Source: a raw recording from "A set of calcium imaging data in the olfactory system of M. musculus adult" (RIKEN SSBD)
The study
The authors use in vivo two-photon GCaMP imaging in adult mice to compare activity in the olfactory epithelium and olfactory bulb during nasal airflow and during odors at several dilutions.

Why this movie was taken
It is one trial of a concentration series with amyl acetate and ethyl hexanoate, collected to compare responses across dilutions; it was not chosen for what it shows. The mouse is tracheotomized, with artificial sniffing at one cycle per 0.6 s (inferred). Mitral/tufted cells, probably their dendrites in glomeruli (inferred), express GCaMP3, brighter when calcium rises. The odor is amyl acetate 1:900 (inferred from the file label). Both panels show the same 509 x 24 µm strip, 0.66 µm per pixel. Top: gray fluorescence. Bottom: dF/F against the mean of 48-53 s, with 4 µm blur: black no change, red +30%, yellow +80%, white +150% or more, blue -25%, cyan -50%. The 207 frames, each the mean of 3 scans, are 0.106 s apart and cover 48.0-69.8 s of a 73 s recording. Odor onset is not recorded; about 55 s is inferred from other sampled trials' signal timing; offset is unknown. There is no sniff trace and no motion or bleaching correction, so tissue shifts can mimic signal changes.

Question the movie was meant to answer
Does calcium change along the strip around the presumed odor period, and if so where, when, in which direction, and with any sniff-related rhythm?

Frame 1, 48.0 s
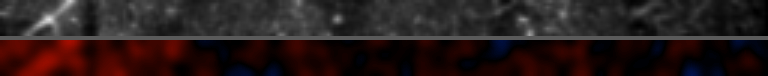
The strip is a thin slice through a living mouse's olfactory bulb, where GCaMP3 reports calcium in mitral and tufted cells, probably in their dendrites within glomeruli. Each glomerulus collects axons from sensory neurons that share one odorant receptor. Their glutamate excites the mitral/tufted tufts, calcium enters through NMDA receptors and voltage-gated channels, and local interneurons restrain or silence some cells. Because the mouse breathes through a tracheal opening, the artificial sniff alone sets when air, and later amyl acetate, reaches the nose. In other work, sensory neurons also respond to airflow itself, so these cells may pulse with the 0.6 s cycle before any odor. The trial asks which stretches of dendrite a 1:900 dilution excites or suppresses beyond that.

The odor is presumably still about 7 s away, so this is the resting state with airflow. A bright oblique process, probably a dendrite, crosses one end among finer neuropil and small bright spots. Calcium signal there and in the adjoining neuropil is roughly 8–11% above the 48–53 s average, and about 17% along the dendrite itself, while most of the strip is near it, with weak scattered dips. That local excess could be spontaneous or sniff-driven activity, but tissue shift or early bleaching could produce it too; one frame cannot separate them.

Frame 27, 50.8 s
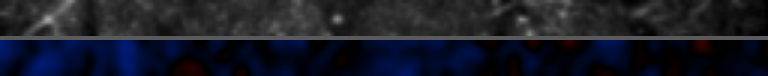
Before the presumed odor, the mitral/tufted tufts already pulse with the artificial sniff. Around the oblique dendrite, calcium peaks near 48.0, 48.5, 49.2, 49.8 and 50.3 s, each time about 7–11% above average, and falls 2–7% below it in between. These steps of about 0.6 s match the sniff cycle. In other work, airflow alone can activate mechanosensitive olfactory sensory neurons and drive rhythmic bulb activity without odor [PMC5179112]; calcium clearance and local inhibition would then produce the falls. Peaks that keep returning to a similar height make bleaching an unlikely cause.

The drive is uneven. Neuropil just beyond the dark gap reaches about 13% above average at 49.8 s but only about 2% in the cycles before and after, while neuropil farther along pulses more weakly. The dendrite and the isolated spot show no sideways motion in step with the pulses, down to about 0.2 µm, and the isolated spot does not brighten with them, so tissue movement is an unlikely main cause. The cells are now in the trough of a cycle, with no lasting change.

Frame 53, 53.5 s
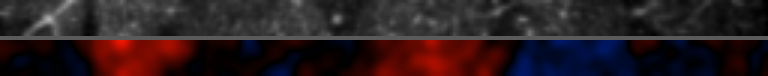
Two separate stretches of mitral/tufted neuropil now respond more strongly than the rest to one sniff. The shared pulse continues in every cycle: calcium around the original dendrite peaks near 51.0, 51.6, 52.1, 52.8 and 53.3 s, about 2–9% above average, and dips up to 10% below in between. Most of the strip rises weakly with it, as expected if airflow drives many sensory axons together.

In the latest cycle, one stretch just past the dark gap beside the dendrite and another between the isolated bright spot and the paired spots reach about 13–15% above average on the whole, and about 20% at their brightest. The dendrite itself has already returned to baseline, and the neuropil beyond the second stretch dips about 6%. The first stretch spans roughly 60 µm and the second roughly 80 µm, a plausible glomerular width, so these are probably two glomeruli receiving stronger sensory input; the dip might be lateral inhibition.

The first stretch was similarly strong at 49.8 s, so its airflow drive seems to vary from sniff to sniff. The rise precedes the presumed odor onset, but that time is uncertain, and spontaneous activity or early odor remain possible.

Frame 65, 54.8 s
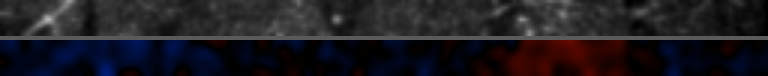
The mitral/tufted neuropil still pulses with each sniff, without a sustained response. The two stretches that rose at 53.5 s fall to about 3–4% by 53.7 s, rise again to about 10–12% at 54.0 s with the next sniff, and are down to about 1–5% in the cycle after that. So they were driven strongly for two cycles, with calcium partly clearing between, and then returned to their ordinary level.

Most of the strip, including the dendrite, rises together at 53.9 s and again at 54.6 s. Across the baseline cycles the regions keep a small, steady order: the end opposite the oblique dendrite peaks first, the original dendrite about 0.1 s later, and the neuropil beyond its dark gap slightly later still. A fixed lag of this kind suggests different airflow latencies or inhibition; one shared focus shift would move all regions together.

By 54.8 s the dendrite end is falling back below average, while neuropil around and beyond the paired spots is about 7% above it. That stretch dipped at 53.5–53.7 s and then rose 7–9% with each of the next two sniffs, so any inhibition was brief, and the present level is only the tail of an ordinary pulse.

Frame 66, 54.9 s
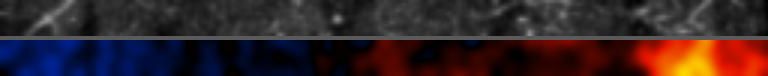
Mitral/tufted dendrites at the end opposite the oblique dendrite have abruptly become active, the largest and most local calcium rise so far. Within one 0.1 s step, a stretch about 85 µm long goes from average to roughly 30–45% above it, peaking at about 60–70% along an oblique process that was barely visible before. The width suits one glomerulus, whose tufts would fire together when their shared sensory axons release glutamate. The timing fits amyl acetate arriving, although odor onset is itself inferred from signals like this. A burst driven by airflow alone is less likely, because this stretch's earlier sniff pulses reached only 3–8%.

The original dendrite's end is about 9% below average, no deeper than its usual trough between sniffs, so the whole strip is not brightening and suppression is not yet shown. Local tissue movement could also bring the new process into focus, but the other landmarks hold position. The neuropil around the paired spots stays about 6% above average, unchanged since 54.8 s. Persistence or repetition with each sniff would support sensory drive.

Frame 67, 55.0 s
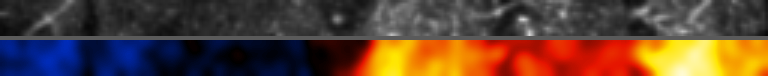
Mitral/tufted tufts across half the strip are now strongly excited, probably as the first sniff carrying amyl acetate drives several glomeruli almost together. The end stretch that led at 54.9 s has climbed past 100% above average around its oblique process. About 0.1 s behind it, a second stretch roughly 90 µm long, between the isolated bright spot and the paired spots, has jumped from near baseline to about 60–90%. The neuropil between them rises less, to roughly 30–50%. In other work, glomeruli differ in latency within a sniff, depending on receptor affinity and odor access.

Activity stops within about 15 µm, just past the isolated spot, which suggests a glomerular border. Beyond it, the original dendrite's side stays slightly below average, but it was already low, so odor-evoked inhibition is not shown. Landmarks hold still while fine neuropil brightens, making movement an unlikely main cause. The second stretch also rose at 53.5 s, which supports my earlier reading of it as one glomerulus. Whether the response repeats with each sniff remains open.

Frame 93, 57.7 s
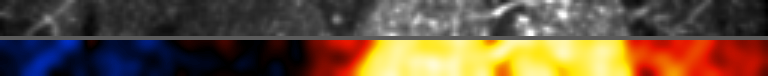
The excited mitral/tufted tufts now separate by time course, which supports distinct glomerular inputs, and each region still pulses with every sniff. The end stretch that led the response is strongest at 55.4–55.5 s, above 150% along its oblique process, and then weakens sniff by sniff: its peaks average about 143, 129, 100 and 77% above average, and it stands near 35–40% at 57.7 s. The central domain, from just past the isolated spot to beyond the paired spots, reaches a plateau by 55.7 s, with peaks of about 130–145% and troughs near 95–125%, and shows little decline. A sharp edge at the dark gap beside the end stretch now divides fading from sustained activity. Receptor adaptation or GABAergic feedback could weaken one input, while continued odor sustains the others.

The end stretch peaks about 0.1 s before the central domain in each cycle, consistent with a shorter latency. The neuropil that rose last at onset is strongly driven, so it is either a slower third glomerulus or part of one domain about 180 µm wide.

The original dendrite and its neighbouring neuropil stay below average through every cycle, 15–19% down at first (about 25% along the dendrite) and 5–15% down later. The sniff pulse there persists at reduced size. This favours lateral inhibition or weaker airflow drive; the dendrite's shape and position change little.

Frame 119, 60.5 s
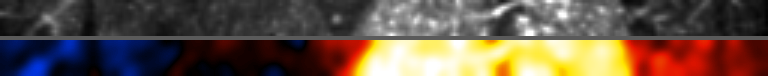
The mitral/tufted tufts in the central 180 µm domain remain strongly excited in every sniff, while drive to the end stretch weakens. The half nearer the isolated spot swings between roughly 85–100% and 130–140% above average, and the half around the paired spots between about 85–100% and 110–125%, within fixed borders. Their peaks recur every 0.6 s and decline by only about 5–10%, so their input, presumably still amyl acetate, shows little net adaptation. The halves rise and fall in step, which fits one large domain or neighbouring glomeruli sharing a drive.

The end stretch pulses slightly ahead of them, but each pulse is smaller: its peaks fall from about 60% at 57.9 s through 46, 36 and 28% to 27% at 60.4 s, with troughs down to about 10%. This steady decline, beside a stable neighbour, suggests adaptation of that sensory input or growing inhibition within that glomerulus; neither is seen directly.

The original dendrite and neuropil beyond its dark gap stay below average in every cycle, from about 3–8% down at sniff peaks to 12–17% down at troughs. Suppression therefore does not simply track central excitation; sustained inhibition or weaker airflow drive could each explain it.

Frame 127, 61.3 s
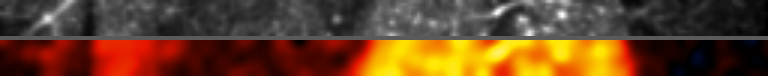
The suppressed mitral/tufted tufts have rebounded just as odor-driven excitation weakens, probably because inhibition lifts or airflow drive returns as amyl acetate clears, although odor offset is unknown. Neuropil beyond the dark gap goes from about 8% below average at 60.8 s to baseline at 60.9 s, then reaches about 30% above by 61.1–61.2 s, larger than any of its pre-odor pulses. The original dendrite's end is still 6% low at 60.9 s but follows at 61.0 s and peaks about 23% above average at 61.1 s. The dark gap and nearby landmarks hold position, so a focus shift is a less likely cause. The stretch beyond the gap also rose at 53.5 s, so it may be regaining its pre-odor airflow input.

The central domain falls to roughly 65–70%, and the end stretch returns to about baseline. At 61.0 s the half of the central domain nearer the isolated spot gives one more, smaller pulse of about 106%, one sniff after the 60.5 s high, while the other half keeps falling. My earlier view that the halves move together therefore needs qualifying; separate glomeruli now look more likely. Whether the rebound lasts is not yet clear.

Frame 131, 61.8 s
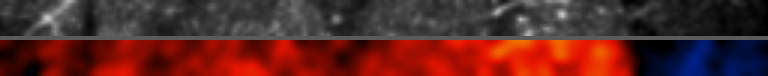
The odor-driven response is ending in most mitral/tufted tufts, probably because amyl acetate has left the nose and calcium is being cleared. The half of the central domain nearer the isolated spot falls smoothly from about 70% above average at 61.3 s to 23% by 61.8 s, with no pulse left. The half around the paired spots behaves differently: it started falling sooner, to 57% at 61.2 s, then pulses back to about 70% at 61.4 s before dropping to 34% at 61.8 s. A renewed pulse in one half alone is further support for separate glomeruli. It comes about 0.3 s after the rebound on the original dendrite's side, so this glomerulus no longer peaks with its neighbours.

The formerly suppressed side fades to roughly 5–12% by 61.5 s, then rises again to 10–20% at 61.7–61.8 s, now across most of the neuropil up to the isolated spot. This second rise comes about 0.6 s after the first, as expected if airflow again drives these tufts each sniff.

The end stretch, first and most strongly excited, now sinks about 6% below average. Feedback inhibition, or adapted sensory neurons that no longer respond to airflow, could explain this; bleaching across the whole strip would not, since the rest stays raised.

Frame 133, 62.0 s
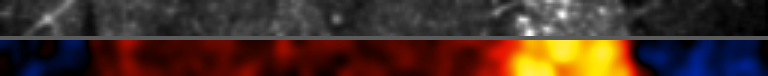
One glomerulus's mitral/tufted tufts are re-excited on a sniff cycle of their own while their neighbours quiet. Across about 80 µm around the paired spots, calcium climbs over two 0.1 s steps from 34% to about 75% above average, roughly 0.6 s after this glomerulus's pulse at 61.4 s. The adjoining half of the central domain falls to about 10%, making separate glomeruli the stronger reading. The spots hold position as they and the surrounding neuropil brighten, so movement is an unlikely main cause.

This rise starts as the broad 61.8 s rise on the original dendrite's side fades, about a quarter of a second later. While the odor response was strong, this glomerulus peaked together with the adjoining half; it now peaks in the gap between the other regions' pulses, nearly half a sniff away. Residual amyl acetate reaching its sensory neurons in another part of the airflow cycle could do this; an odor-offset burst or release from rhythmic inhibition would also fit.

The original dendrite's end slips about 2% below average and the end stretch stays about 6% below. Inhibition recruited by the active glomerulus might contribute, but the dendrite's dip is no larger than its pre-odor fluctuations.

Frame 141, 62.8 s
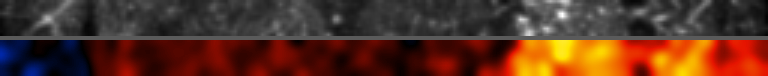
The mitral/tufted tufts in the end stretch are excited again by the sniff, so the low calcium there at 61.8–62.1 s was a pause rather than lasting loss of their input. Calcium goes from about 7% below average at 62.1 s to 19% above at 62.3 s, falls to 3% at 62.6 s, then climbs to about 50% by 62.8 s, with roughly 65% along the oblique process.

The glomerulus around the paired spots pulses in opposite phase: it peaks at about 75% at 62.0 s, falls to 45% at 62.4 s, peaks at 82% at 62.6 s and is falling again at 62.8 s. Its peaks lie 0.6 s apart, fitting sniff-paced input, and the end stretch peaks about 0.3 s after each of them. During the strong odor response the two had peaked within 0.1 s of each other, so their timing has separated. Residual amyl acetate or returning airflow drive could sustain both.

The end stretch rises as its neighbour falls, which would fit rhythmic inhibition between them as well as inputs arriving at different phases. The change at 62.3 s is shared by the original dendrite's side, which rises about 5–17%, while the paired-spot glomerulus falls; a single focus shift would not easily produce opposite changes. At 62.8 s that side is beginning another rise, much smaller than the end stretch's.

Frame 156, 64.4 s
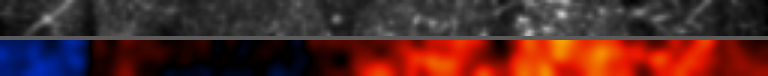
The mitral/tufted tufts are redistributing their activity: the half of the central domain nearer the isolated spot, nearly quiet at 62.8 s, is slowly recruited again. Calcium there climbs from about 8% above average to 18% by 63.3 s, holds, then reaches about 27% at 64.4 s, and about 40% at its brightest points. Residual odor, returning airflow drive or fading inhibition could each do this.

The glomerulus around the paired spots peaks at 63.2, 63.8 and 64.4 s, again 0.6 s apart, but each peak is lower: about 74, 66 and 42%. Between them it dips to 41% and then 29%. The end stretch peaks in those dips, at 62.9, 63.5 and 64.1 s, with 50–60% overall and about 80% along its oblique process. These two inputs are therefore in nearly opposite sniff phase, and the first is waning.

The original dendrite's side follows the end stretch by less than 0.1 s: it sinks 9–12% below average at 63.2, 63.9 and 64.4 s, when the paired-spot glomerulus is high, and recovers in between. Airflow drive followed by calcium clearance would do this; in other work, inhaled clean air can also suppress some mitral/tufted cells [PMC6597857]. The dendrite and isolated spot do not move in step with the sniff, so sniff-locked movement is unlikely to explain these opposite swings.

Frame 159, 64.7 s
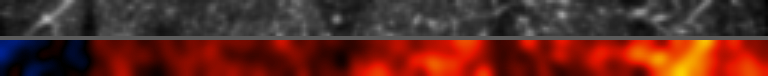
The mitral/tufted tufts repeat, about 0.6 s later, the handover seen at 64.1 s, which strengthens the case that sniff-paced inputs reach these glomeruli at different phases. The end stretch rises from about 28% above average at 64.4 s to 52% by 64.6 s, and to about 70% along its oblique process. Meanwhile the glomerulus around the paired spots decays from about 42% to 19%, and its latest high is weaker than the earlier cycles' 65–80%. Residual amyl acetate clearing, or adapting sensory input, could explain that decline.

The half nearer the isolated spot holds at about 27–29%, with a sharp border between it and the fading glomerulus. This again favours separate inputs.

The formerly suppressed neuropil rises from near baseline to about 12–14%, and the original dendrite's end climbs from 12% below average to 3% below, slightly later than the end stretch. Returning airflow drive or waning inhibition would fit.

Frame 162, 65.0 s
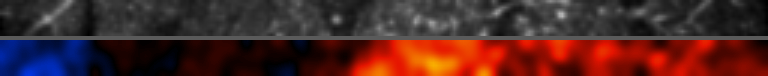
Sniff-paced drive has shifted again among the mitral/tufted tufts. The end stretch is in its falling phase, with calcium dropping from about 48% above average at 64.7 s to 20%, and along its oblique process from about 65% to 26%. The half of the central domain nearer the isolated spot meanwhile climbs from 27% to about 39%, making it the most active glomerulus. Its regrowth since 62.8 s could reflect returning airflow input, residual odor or fading inhibition. The glomerulus around the paired spots dips to 13% and recovers only to about 22%; its peaks keep shrinking, as expected if its odor drive is waning. Both central halves now rise as the end stretch falls.

The original dendrite's side falls from 3% to 12% below average, about 0.6 s after its 64.4 s low; its lows at 63.2, 63.9, 64.4 and 65.0 s keep the sniff rhythm. Neuropil beyond the dark gap slips back to near baseline alongside it. Rhythmic inhibition or calcium clearance between airflow inputs would fit.

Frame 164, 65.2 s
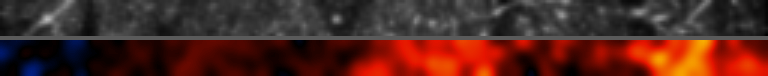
The mitral/tufted tufts go through the same handover again, after 64.1 and 64.6 s, so repeated sniff-paced input at different phases is the best reading. The end stretch leads: its calcium climbs from about 20% above average to 44% at 65.2 s, and to about 60% along its oblique process. This peak is lower than the 59% and 52% of the two preceding cycles, so its drive is fading slowly, while the glomerulus around the paired spots fades faster, falling from about 21% to 11%, its lowest since the odor response began.

The half nearer the isolated spot eases from 39% to 29%, so its climb has paused; its small swings fall in the gaps between the end stretch's pulses.

The original dendrite's end is still 11% low at 65.1 s, then recovers to 2% below average by 65.2 s, while neuropil beyond the dark gap rises to about 4%. This lag of about 0.1 s behind the end stretch resembles earlier cycles and the order seen before the odor. It would suit a later airflow input or lifting inhibition.

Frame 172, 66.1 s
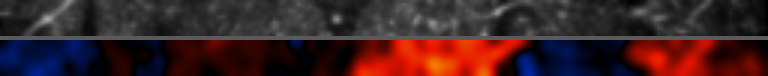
The glomerulus around the paired spots has lost its odor-driven excitation, so its mitral/tufted tufts now dip slightly below their pre-odor calcium level after their last weak sniff-paced rise. Calcium recovers only to about 12% above average at 65.6 s, then falls to about 4% below by 66.1 s. Adapted sensory axons, lingering inhibition or loss of the airflow drive present at baseline could cause this undershoot. A dark structure at the glomerulus's edge has shifted by a fraction of a micrometre, so slow drift may exaggerate the local dip there.

The end stretch drops to 18% at 65.6 s and returns at 65.9 s, another sniff-spaced rise. It reaches only 38%, continuing its slow decline. The half nearer the isolated spot stays at 24–38%, with only shallow modulation, suggesting sustained input or slow calcium clearance.

The original dendrite's end sinks about 13% below average at 65.7 s, recovers to 2% below at 66.0 s, then dips again, keeping the 0.6 s rhythm.

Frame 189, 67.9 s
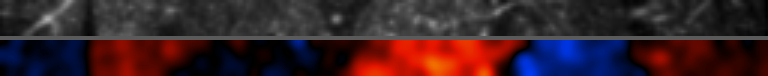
Sniff-paced activity continues, but the balance between glomeruli is changing. In the end stretch, mitral/tufted calcium is high at 66.4, 67.0 and 67.7 s and low between. Its peaks shrink from about 32% above average to 21%, as expected if residual odor drive is fading. Just beyond the original dendrite's dark gap, neuropil peaks slightly later in each cycle, at 66.6, 67.2 and 67.8 s, a lag of roughly 0.1–0.2 s like the one before the odor. These rises grow from about 9 to 13% over some 60 µm, the stretch that rose at 53.5 s, so its airflow input may be returning.

The glomerulus around the paired spots sinks further, to about 12% below average, and has lost its sniff pulses altogether. Lasting inhibition or lost airflow drive could explain this; uniform bleaching would not. Its neighbour nearer the isolated spot holds at about 25–38% in an almost fixed pattern, with a shallow pulse opposite to the end stretch, suggesting tonic firing. A thin oblique process becomes visible as the paired spots dim, so a slow local focus drift could contribute here.

The original dendrite keeps its full rhythm, swinging from about 13% below average to baseline or slightly above (0–3%) at each sniff peak.

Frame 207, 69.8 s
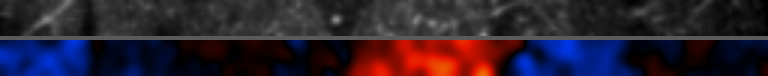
The odor response has given way to weaker sniff-paced activity, but the mitral/tufted tufts have not returned to their pre-odor state. The end stretch still pulses, high at 68.2, 68.8 and 69.5 s (about 15–21% above average, 25–30% along its process), and falls nearly to baseline between pulses. This fits sensory input that clears between sniffs, whether from residual odor or airflow alone.

Neuropil beyond the dark gap still pulses, but its peaks shrink from about 6 to 3% and its troughs now dip below average, so its stronger drive at 67.9 s did not last. Instead, the adjacent 85 µm toward the isolated spot rises at 69.0 and 69.5 s, by about 5 and 10%, just after the end stretch. The original dendrite recovers to near average with the same sniffs and falls 9–14% below between them. This order of peaks is the one seen before the odor, so most regions are back on the airflow rhythm.

The glomerulus nearer the isolated spot eases to roughly 17–27%, while the one around the paired spots stays about 12% below average without a sniff pulse. Such opposite aftereffects in neighbours suggest lasting excitation in one and inhibition or lost drive in the other, although slow local focus drift, hinted at by the thin process now visible near the paired spots, could add to the dip.

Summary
In each glomerulus, sensory axons sharing one odorant receptor excite mitral/tufted tufts, while interneurons restrain them. GCaMP3 reports the resulting calcium, probably in those tufts. From 48.0 to 54.8 s the tufts pulsed with every 0.6 s sniff, by up to about 10–15%, without a lasting response. At 54.9 s the end stretch opposite the oblique dendrite was excited, and about 0.1 s later so was the central domain, probably by amyl acetate. The end stretch exceeded 150% along its process by 55.4 s, then its sniff peaks fell to about 27% by 60.4 s. The central domain kept pulsing between about 85 and 145% until 60.5 s, while the original dendrite's side stayed 5–19% below average.

From 60.9 s that side rebounded by 20–30% as the central response fell, perhaps because odor had cleared. The central halves then diverged, suggesting two glomeruli: the half around the paired spots kept pulsing until about 65.6 s, but nearly half a sniff out of step with the other regions. At 69.8 s the half nearer the isolated spot was still about 25% up, its neighbour around the paired spots was 12% down, and the original dendrite's end was in a trough 14% below average.

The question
Answered for this trial, except for the stimulus itself. Calcium rises at 54.9–55.0 s in the end stretch and central domain, with a sharp border near the isolated spot; the original dendrite's side falls from about 55.0 s until 60.8 s, then rebounds at 61.0–61.8 s. A 0.6 s rhythm is present throughout, including clearly before the odor, with the end stretch peaking first, the dendrite about 0.1 s later and the neuropil beyond its gap slightly after that. Sideways motion locked to the sniff was not detectable down to about 0.2 µm, and the isolated spot did not pulse, so movement is unlikely to be the main cause; slow drift of about 0.5 µm, and a small axial component, remain. The same regions responded in the companion amyl acetate trials (1:100, 1:2700 and 1:8100), but not at onset in an ethyl hexanoate trial (1:2700), which supports an odor response. There is still no sniff trace, recorded odor time or air-only control.

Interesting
1. After the odor, the paired-spot glomerulus switches sniff phase: it peaked within 0.1 s of the end stretch during the odor and about 0.3 s away from it afterwards, while the other rhythms kept their timing. In companion trials this late pulsing is absent at 1:2700 and 1:8100 and lasts to the end at 1:100, so it probably depends on odor dose, perhaps through residual odor reaching the epithelium in another part of the airflow cycle. I am fairly sure of the switch, unsure of the cause; a recorded sniff and odor trace with longer washout would test it.

2. The neighbouring central glomeruli end in opposite states. The same divergence follows 1:2700 and 1:8100 amyl acetate, with one half about 17–22% up and the other about 8–10% down, so focus drift alone is unlikely. In other work, mouse bulb glomeruli show inverted responses that persist after odor offset [PMC13066794]. Local GABA receptor block, and imaging of the sensory axons, would separate inhibition from lost input.

3. The original dendrite's side is suppressed during the odor and rebounds around 61 s. In the ethyl hexanoate trial it fell just as much at onset while the central and end glomeruli stayed near baseline, so inhibition from those glomeruli is not required. Inhibition from glomeruli outside the strip, or odor reducing airflow-driven input, could explain it. I am fairly sure of the sequence, unsure of the mechanism; imaging sensory axon terminals beside mitral/tufted cells would show whether the input itself falls.

